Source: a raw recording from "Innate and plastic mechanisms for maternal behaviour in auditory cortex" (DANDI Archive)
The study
The authors image calcium in excitatory or inhibitory neurons of the auditory cortex of female mice while playing pure tones, pup distress calls, or calls morphed in tempo. They ask how much of the cortex's sensitivity to pup calls is innate and how experience with pups and oxytocin shape it.

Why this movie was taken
It is one of many recordings made at stages of co-housing so that responses can be compared across stages and sounds. Mouse NV32 (C57BL/6) is a virgin female co-housed with a mother and litter, imaged in vivo 24 h after she first retrieved pups. Prototypical calls, with the most common interval between syllables, were played (session label: 71b, j6a, 61f); sound times are not stored, so no brightening can be tied to a call. One grey panel: two-photon imaging of a calcium indicator (not named) in excitatory neurons; a cell brightens as calcium rises with firing. The clip is an excerpt (raw frames 492-725 of 1220), 232 frames over 59.14 s, about 0.26 s apart. Three-frame running mean (0.8 s), light smoothing, fixed contrast; no correction for motion or bleaching. Scale not recorded; the picture may be rotated or mirrored. Not chosen for its content, it may be uneventful.

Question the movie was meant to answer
Do excitatory neurons change in brightness during the recording with prototypical calls, which ones, when, and together or separately?

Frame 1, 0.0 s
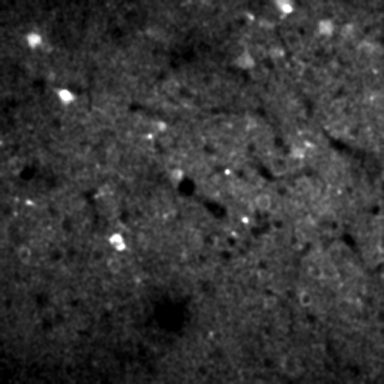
Most excitatory neurons in this patch of auditory cortex look quiet, or at least carry little calcium: their bodies are faint rings, barely brighter than the surrounding neuropil, the mesh of dendrites and axons that also holds indicator. The rings arise because the indicator stays in the cytoplasm and out of the nucleus. A few bodies are bright: two toward the upper left, one cut by the top edge, and one at mid-left that is a single cell with bright cytoplasm around a small dark nucleus. They could be firing. In the filled ones, steady brightness could also mean heavy expression or poor calcium control, and only change over time can separate these. The small bright spots may be processes or autofluorescent granules. Blood vessels carry no indicator, so they probably make the dark round and elongated gaps, while the broad dark patch is perhaps shadow from a vessel above.

When a neuron spikes, voltage-gated channels admit calcium; the indicator typically brightens within a fraction of a second and fades over a second or so, so brief bursts should just be resolved here. In awake rats, a sound typically drives fewer than 5% of auditory cortex neurons hard at any instant (PMC2214813), probably in part because local inhibition holds the rest in check. The experiment asks which cells pup calls recruit in a virgin that began retrieving a day earlier. In co-housed virgins, cortical responses to calls grew up to retrieval onset and were lower 24 h later, perhaps through inhibitory plasticity (PMC8387235).

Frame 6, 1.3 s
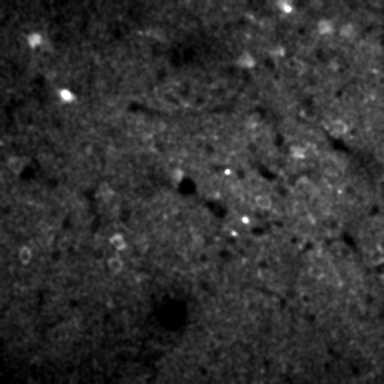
Several bright neurons are clearing calcium together, probably after bursts they fired close together just before the excerpt. The mid-left cell is fastest: it dims over about a second to a faint cytoplasmic ring around a dark centre. The upper of the two upper-left bodies, a neuron cut by the top edge and one near the top right fade more slowly over the same time. Pumps and exchangers would be expelling calcium as the indicator unbinds, and cells with larger loads or weaker pumps take longer. The lower upper-left body has barely dimmed, which still fits heavy expression, though sustained firing is not excluded. Because the onset lies before the first frame, a shared start cannot be confirmed.

Other structures do not follow. Rings at the far left and beside the elongated vessel at right become clearer, which could mean new calcium entry. Small bright spots near and right of the central vessel hold or briefly gain signal while others fade, so they are probably separate processes. Vessels stay equally sharp, so a depth change need not explain the dimming.

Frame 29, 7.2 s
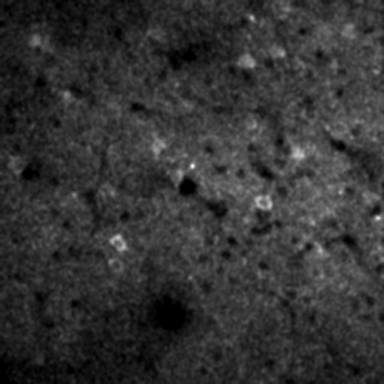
Several excitatory neurons gain calcium almost together at the end of this interval, after a mostly quiet stretch. The mid-left cell that dimmed earlier fades almost into the neuropil by 3.3 s, then its cytoplasmic ring lights up again between 6.1 and 7.2 s. In the same second, a ring right of centre brightens, as do a body above and left of the central vessel and a small spot beside it, probably a process. The neuropil around them also rises slightly, so shared synaptic drive is plausible, but a call cannot be assigned. Vessel outlines stay put, which makes a depth change unlikely.

Other cells fire separately: an upper-left ring appears briefly at 3.3 and again at 5.1 s, and a lower-right one at 3.3 s.

The filled upper-left body declines steadily over six seconds, so its brightness was not fixed heavy expression as I suggested; it is probably clearing a large calcium load. Several small spots fade by 3.3 s, favouring active processes over autofluorescent granules.

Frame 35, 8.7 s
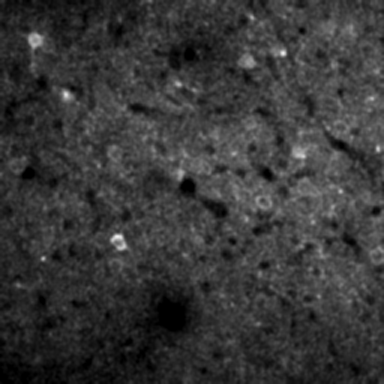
The excitatory neurons that fired together are now recovering at different rates, so their shared onset did not mean equal spiking. The ring right of centre and the body above and left of the central vessel lose most of their calcium signal by 7.7 to 7.9 s, and the small spot beside the vessel vanishes, as expected after brief bursts. The mid-left cell keeps rising to 7.4–7.7 s before dimming, so it probably fired longer. A spot beside an upper-right body brightens from 7.7 s and fades from 8.4 s, after that group, suggesting separate activity.

From 8.4 to 8.7 s, both upper-left bodies brighten sharply, the upper one with a thin process below it, and the mid-left cell brightens again. The two upper-left bodies roughly double within half a second, so this is probably a second joint burst. Vessels across the field lose some sharpness from about 8.2 s and a thin left-hand vessel fades, so the tissue has probably also shifted slightly in depth. That may account for some of the faint rings and dark streaks that appear, but hardly for so large a rise in cells that were already in view. The vessels were sharp through most of the lower upper-left body's earlier decline, so that was probably true clearance.

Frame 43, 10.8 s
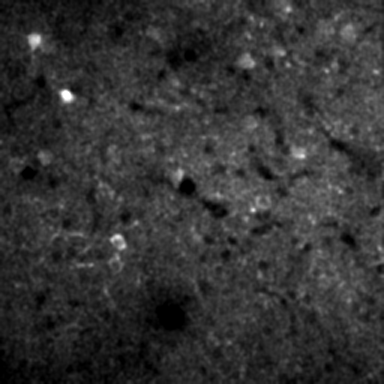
The widest shared event so far unfolds: both upper-left bodies and the mid-left cell take up calcium together, then part ways. The upper body and the mid-left cell peak at about 9.2 s and the lower body at about 9.7 s. A neuron cut by the top edge follows, peaking near 10.0 s. Fainter bodies and a tangle of thin processes between these cells light at 9.0–10.2 s, and the neuropil rises with them, which suggests shared synaptic drive. The mid-left cell dims by 10.5 s to a clear ring, while the lower upper-left body stays intensely bright to the end, so it probably fired longer or clears calcium more slowly. A depth shift alone would hardly give such different time courses in cells that stay in place. The mid-left cell's thin process, with a bright spot at its far end, appears and fades with the body, consistent with spikes invading a dendrite.

Vessels are least sharp near 9.2 s and recover by 10.8 s, so a brief depth shift probably adds some of the oblique fibres and removes a far-right ring. Different fibres appear beside the mid-left cell from about 10.2 s and may be its own dendrites. Most ringed neurons still stay quiet, so this is a shared event of a subset.

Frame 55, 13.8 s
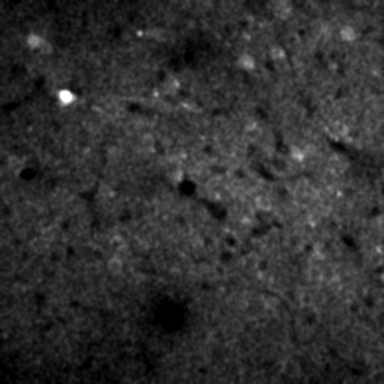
The mid-left neuron finishes clearing its calcium, while the lower upper-left body dips and then reloads. The mid-left cell's ring is still bright at 11.3 s, drops sharply by 11.8 s and is nearly lost by 12.3 s, as expected once spiking stops and pumps and exchangers catch up. The faint ring of the neuron just below it persists, which argues against a simple loss of focus. The fibres beside the cell fade over the same second, which supports their being its own active dendrites.

The lower upper-left body loses about a fifth of its signal between 11.5 and 13.1 s, then climbs past its earlier level by 13.8 s and looks larger. That fits renewed firing onto calcium not yet cleared, though display saturation hides the true peak. The body above it keeps fading slowly, so the two are no longer active together.

A small spot near the top brightens from 12.8 s, and spots and streaks join it along the elongated upper vessel by 13.8 s, about when the lower body reloads. These could be active processes, although vessels at lower right lose a little sharpness at that moment. Most neurons stay quiet, with no shared burst.

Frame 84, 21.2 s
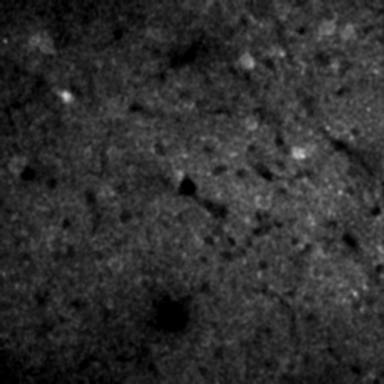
The lower upper-left neuron finally loses its calcium load, after about ten seconds of intense signal. It stays saturated to about 17.4 s, shrinks slightly by 18.7 s, then dims by 20.0 s and markedly by 21.2 s. The fall probably began earlier, hidden by display saturation. Spiking has probably stopped or slowed, letting pumps and exchangers catch up. This makes permanently poor calcium control less likely, although slow clearance could have prolonged the signal. Its neighbour above faded earlier, so the two do not recover together.

At 15.1 s, paired spots and a short streak in the right-hand neuropil light up and are gone by 16.4 s. Their thin shape and brevity suggest calcium entry into individual dendrites or axons, without a matching shared burst in cell bodies. The spots and streaks along the upper vessel fade too.

Clearer faint bodies at the far left and upper right, with altered fine vessels, may reflect slight drift. The mid-left neuron remains quiet.

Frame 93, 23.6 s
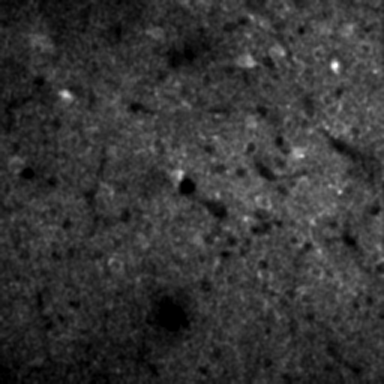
A small structure at upper right takes in a large calcium load at the end of this interval. It is only a faint spot until 23.0 s, yet by 23.6 s it is the brightest object in the field. It is more compact than the ringed cell bodies, so it may be a thick dendrite cut in cross-section, or the edge of a soma. A burst of spikes opening its calcium channels would explain so fast a rise.

It does not act quite alone. The ring of a neighbouring neuron brightens at 23.6 s, a long thin process begins to show further down on the right, and the neuropil rises slightly with them. Vessels keep their sharpness through this step, so real calcium entry explains it better than a change of depth, and shared input to a few cells is plausible. The small rise in the body beside the central vessel is too slight to read.

Before this, paired spots at lower right brighten at 21.5–22.0 s and fade from 22.5 s, suggesting brief calcium entry into processes. The lower upper-left neuron stops dimming and holds a modest signal, perhaps residual calcium or low-rate firing. Most cell bodies stay quiet.

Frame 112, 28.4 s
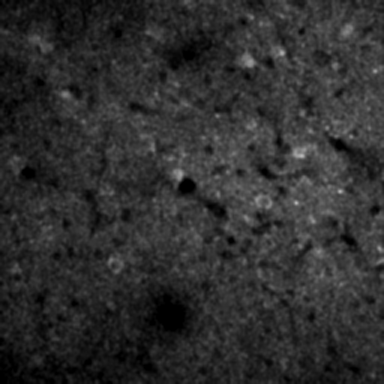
The compact structure at upper right clears its calcium within about a second. It peaks near 23.8 s, is still intense at 24.3 s, drops sharply by 25.1 s and then remains a faint spot in the same place. That course fits a brief burst whose calcium is pumped out and unbinds from the indicator. The structure stays visible after dimming and the vessels keep their sharpness, so drift is an unlikely cause of its flash.

The lower upper-left neuron resumes its slow decline, fading most between 24.3 and 26.1 s to near its surroundings. It had not settled at a steady level; residual calcium is probably still draining as firing subsides.

A pinpoint beside the ringed neuron right of centre appears at 26.9 s, peaks near 27.6 s and is fading by 28.4 s. The neighbouring ring does not flare with it, so this is probably local calcium entry in a dendrite or axon. Most cell bodies hold steady, and after the brief event at 23.6–24 s these separate time courses give no sign of shared recruitment.

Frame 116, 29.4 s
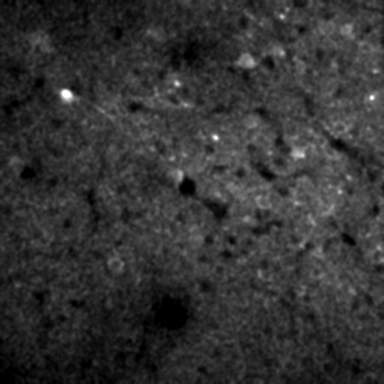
The lower upper-left neuron, which spent some twenty seconds accumulating and clearing calcium, fires again. Its body is faint until 28.7 s, rises from 28.9 s and saturates by 29.4 s. Frame averaging stretches the rise, so spikes may have opened its calcium channels more abruptly. A thin oblique process beside it emerges by 29.2 s and sharpens with it. The same process lit with this neuron near 9.2 s, so it is probably one of its dendrites, though no continuous link is visible.

Several separate small structures join in: one near the right edge rises from 28.9 s, while spots near the upper vessel and above the central vessel become bright by 29.4 s. One spot above the upper vessel also lit near 9.2 s. They are probably dendrites or axons, some perhaps belonging to the same neuron and others sharing its input, for few other cell bodies flare. Vessels stay as sharp as usual through this step and the body was already visible in place, so calcium entry explains the event better than a depth shift.

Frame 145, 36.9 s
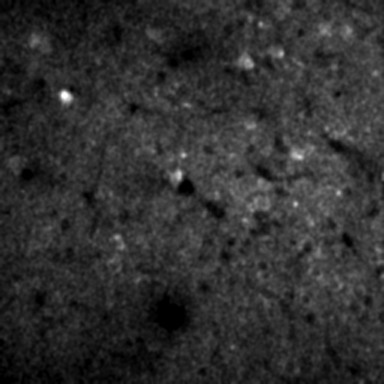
A neuron near the upper right fires strongly, while nearby processes activate twice. Its faint body becomes a bright cytoplasmic ring by 32.0 s, stays intense at 33.3 s, then dims to near its starting level by 36.9 s, as expected when calcium entry stops and pumps and exchangers clear the load.

By 32.0 s, spots on either side of the ringed neuron right of centre, a streak beside the central vessel and a long thin process are also bright. The right-hand spot and the streak fade by 33.3 s, then return at 34.3 s with compact spots at the far right and streaks at upper left. Two of the far-right spots also lit together at 31.0 s. This recurrence suggests branches of one cell or shared input; the ringed soma does not flare with them, and the vessels stay sharp.

The mid-left neuron fires three times: it peaks near 31.0 s, is low by 31.7 s, rises again to 34.8 s and is brightest at 36.1 s, before fading by 36.9 s. A bright body at right, above the ringed cell, gains signal briefly at 35.1–35.6 s, and one just above the ringed cell does so faintly near 36.6 s. The upper-left neuron stays bright throughout, with a dip and reload near 35 s, so it keeps firing intermittently or clears slowly.

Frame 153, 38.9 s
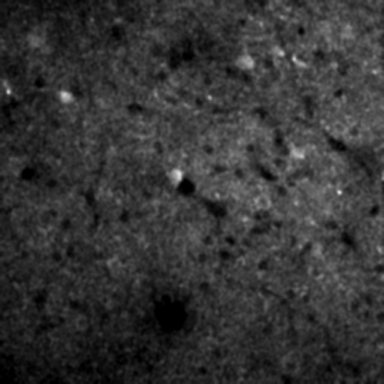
The upper-left neuron begins to clear its calcium after about eight seconds of intense signal, probably because spiking has slowed or stopped. Its body stays bright to 37.6 s, shrinks and dims through 38.1 s, and is clearly weaker by 38.7 s. It still stands out from the neuropil, so clearance is incomplete.

A short curved process at upper right takes the opposite course: barely visible at 37.1 s, it is bright by 37.6 s and stays so. Its shape suggests calcium entry along a stretch of dendrite or axon, and the nearby cell bodies do not rise with it. Meanwhile, the spots beside the ringed neuron and above the central vessel fade by 37.6 s.

The mid-left ring and its lower neighbour are clear until about 38.1 s and nearly lost by 38.7 s. Faint upper-right bodies weaken and fine vessels change in that same step, so a depth shift probably contributes. The far-left process appearing then, and the slight brightening of the body beside the central vessel, are equally uncertain. No shared burst is evident.

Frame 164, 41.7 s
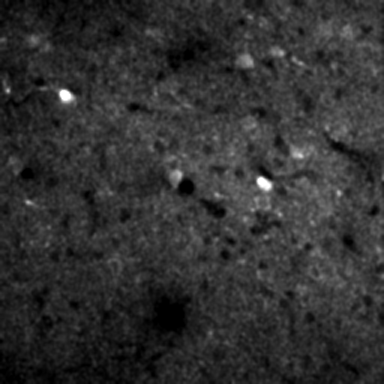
A neuron just above the ringed cell right of centre probably fires a strong burst. It is lost in the neuropil through 40.7 s, bright by 41.2 s and saturated by 41.7 s, as expected if spikes open its calcium channels abruptly. The vessel branch beside it is already in view by 39.9 s, when the body is still dark, so a depth shift alone explains the flash poorly. The ringed cell does not flare with it.

The upper-left neuron had started its rise over a second earlier. Its clearance stops near 39.4 s, and it reloads from 39.9 s to saturation by about 40.7 s. A thin process on its left then sharpens, consistent with calcium entering a dendrite. The two bursts therefore do not share an onset.

The mid-left ring returns around 39.9 s and fades by 40.7 s, while its lower neighbour persists faintly. The curved upper-right process loses calcium gradually, and a short far-left process lights at 41.7 s. Most cell bodies stay quiet.

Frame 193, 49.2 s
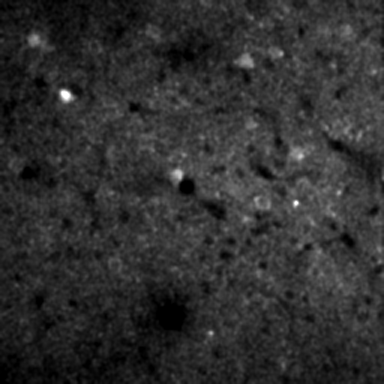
Excitatory neurons fire in a staggered sequence, with a close cluster near 44 s and a clearer overlap near 46.9 s. The neuron above the ringed cell clears most of its load by 43.5 s, brightens again to about half its first peak at 44.5 s and is nearly lost by 45.6 s, as expected after two brief bursts. Between these, the upper of the two upper-left bodies rises from 43.0 s and saturates by 43.8 s, with a thin process below it probably a calcium-filled dendrite; it then declines over about five seconds. The neuron near the top right brightens weakly at 43.5 s. The lower upper-left neuron dips to 43.8 s, then reloads at 44.8 and again at 47.4 s, so it keeps its own rhythm while never fully clearing.

From 46.6 s the ringed cell brightens, as does a cytoplasmic ring beside the elongated right-hand vessel, and both peak near 47 s. Two spots at the far right that lit together near 31.0 and 34.3 s light again with them. The ringed cell fades by 47.9 s; the other persists then and is nearly gone by 49.2 s. Shared input is likely for this small group, but most cells stay quiet. Spots beside the ringed cell light by 45.6 s, before its soma, so they could be its dendrites receiving input, or another cell's processes.

A pinpoint to its right is bright from 47.9 s, probably an active process.

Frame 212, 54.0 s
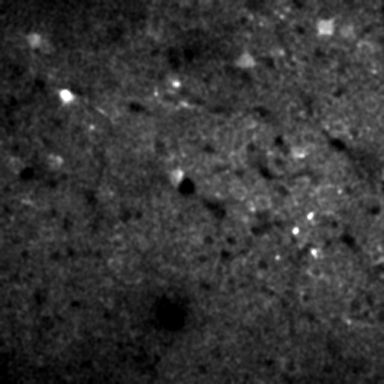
The neuron near the top right fires a second strong burst, and then many scattered structures brighten together. This is the cell that fired at 32.0 s, in the same place. It is weak at 50.7 s, stands out by 51.7 s, is brightest near 52.8 s, saturates through 53.3 s and is dimming by 54.0 s, as expected once calcium entry stops. Short spikes radiate from its body, probably calcium-filled proximal dendrites. Vessels and neighbouring bodies stay in place as it rises, so this is probably real firing.

Between 53.3 and 54.0 s, the lower upper-left neuron reloads after a slow decline, a faint body at far left appears, the mid-left ring just begins to show, and spots light above the upper vessel and below and right of the ringed cell. The oblique process beside the upper-left neuron and a spot above the upper vessel also lit with this neuron near 9.2 and 29.4 s. Vessels are as sharp as usual here, so the recurrence points to its own branches or to shared input rather than to a repeating depth shift. The intense spots right of the ringed cell rise within half a second of one another and are probably branches driven together.

Vessels do blur briefly at 49.4–50.2 s, when the body beside the central vessel dims, so that dip may be movement. The earlier pinpoint beside the ringed cell fades from 50.7 s.

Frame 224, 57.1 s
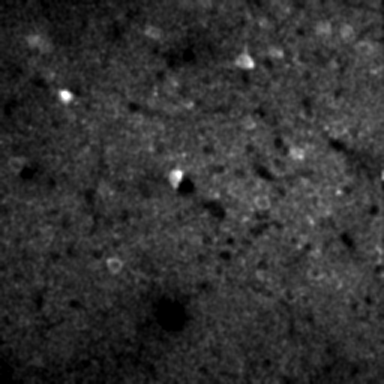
A pyramidal-shaped neuron near the top fires a burst of its own. Its triangular body is dim through 54.5 s, brightens sharply by 55.0 s, peaks near 55.6 s and then fades, consistent with rapid calcium entry followed by slower clearance. A thin process rising from the body brightens with it, so spikes have probably carried calcium into a proximal dendrite. The body was already in view, which argues against drift alone.

The mid-left neuron and its lower neighbour fire in turn. The mid-left ring climbs to a peak near 54.8 s and is gone by 55.8 s; just then the faint ring below it, above the broad dark patch, brightens for the first time and peaks near 56.3 s. The two rings lie about one cell apart and are both in view at 54.5–55 s, so these are two separate bursts about 1.5 s apart, and drift is not needed.

The scattered processes that lit at 54.0 s are losing calcium. The three intense spots right of the ringed cell fade from 55.0 s and are almost gone by 56.1 s, while spots beside that cell peak later, near 54.5 s. This staggered decay fits brief activity better than a focus change. The top-right neuron also finishes clearing. The body beside the central vessel gains signal gradually, and the lower upper-left neuron stays loaded.

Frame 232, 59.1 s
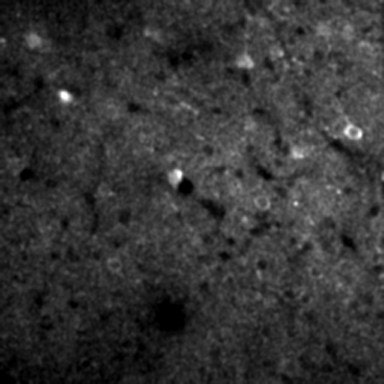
The neuron beside the elongated right-hand vessel fires a second strong burst. This is the cell that lit near 46.6 s, in the same place and with the same process. It is barely a faint ring at 57.3 s, bright by 57.9 s, and strongest around 58.1–58.6 s. The thick cytoplasmic ring then holds with little decline to the end, so calcium entry may be continuing or clearance has just begun. Its nucleus stays dark, and a thin straight process leaving the body lights with it, probably a proximal dendrite invaded by spikes. Vessels lose a little sharpness here, but the neighbouring bodies keep their places and the ring rises several-fold, favouring firing over drift.

Other neurons are recovering. The ring above the broad dark patch dims quickly by 57.9 s but remains faintly visible, supporting calcium clearance. The triangular neuron fades more slowly, while the lower upper-left cell stays loaded. A pinpoint right of the ringed cell lights by 58.9 s, probably in a process. The excerpt ends as it mostly ran: neurons bursting at separate times, with no population-wide burst.

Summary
Excitatory neurons in this patch of auditory cortex mostly hold little calcium and fire strong bursts, usually singly or in small groups. Spikes open voltage-gated channels, calcium enters and brightens the indicator, then pumps and exchangers clear it. Inhibition probably helps keep activity sparse, but it is not imaged here.

At the start, five bodies clear calcium together, probably after bursts just before the excerpt. The mid-left neuron fires again near 7.4, 9.2, 31.0, 34.8, 36.1 and 54.8 s. The lower upper-left neuron reloads at 9–10 s, stays loaded to about 18 s, drains by 28.4 s, reloads at 29.4 s and by 40.7 s, and remains bright at the end. Its upper neighbour fires at 9.2 and 43.8 s. Several cells fire twice: one at the top right (32.3 and 52.8 s), one beside the right-hand vessel (47.1 and 58.4 s) and one above the ringed cell (41.5 s, weaker at 44.5 s). A triangular cell (55.6 s) and the mid-left cell's lower neighbour (56.3 s) fire once. Small processes flash throughout. Vessels blur slightly near 8–10, 37–39, 49.4–50.2 and 57–59 s, so depth shifts probably contribute then, but not at 29.4 or 54.0 s.

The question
Yes, some excitatory neurons change brightness, mostly separately. The clearest are the lower upper-left neuron (bright at 10.8, 41.7 and 59.1 s, near its surroundings at 28.4 s), the mid-left neuron (bright at 0.0 and 10.8 s, absent at 28.4 s), the cell above the ringed cell (41.7 s) and the cell beside the right-hand vessel (59.1 s). The widest shared event is at 9.0–10.2 s: both upper-left bodies, the mid-left cell, a top-edge cell, many processes and the neuropil rise together, about a quarter of the structures that are ever active, although a depth shift adds to it. Smaller groups brighten together near 7.2, 23.6, 29.4, 46.9 and 54.0 s. No population-wide burst appears. Without sound times, the movie cannot show whether calls caused any change. In another recording of this field, made with pure tones at the same stage, the upper-left and top-right neurons also load and drain over seconds, so that pattern is not specific to pup calls.

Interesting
1. The lower upper-left neuron holds calcium for many seconds, and takes about 3.7 s to lose half its signal, against roughly 0.5–2 s in most others. It could fire in long trains, or clear calcium slowly because of heavy expression. Poor health is less likely, since it drains to near its surroundings here and with tones. A sparse set of auditory cortex neurons in sound-trained mice fires prolonged bursts (PMC7459331). Cell-attached recording during imaging, with unsaturated traces, would separate these.

2. Small processes flash without a flare in nearby cell bodies, as at 15.1 s, and some recur. Two far-right spots light together near 31.0, 34.3 and 47 s. An oblique process and a spot above the upper vessel light with the lower upper-left neuron at 9.2, 29.4 and 54.0 s. They could be branches of one cell, or separate processes sharing input. I am fairly confident that these are real, because vessels were sharp at most of those times. Sparse labelling and fast volumetric imaging would trace their parents.

3. The body beside the central vessel roughly doubles its signal from about 30 s to the end, with a dip at 49.7–51.7 s. It could be slowly increasing its firing, or slow movement could be bringing it into focus. The vessel beside it keeps its size and the rise does not follow the loss of vessel sharpness, which favours firing, with low to moderate confidence. Motion-corrected volumes, with running and vessel diameter tracked, would test this.

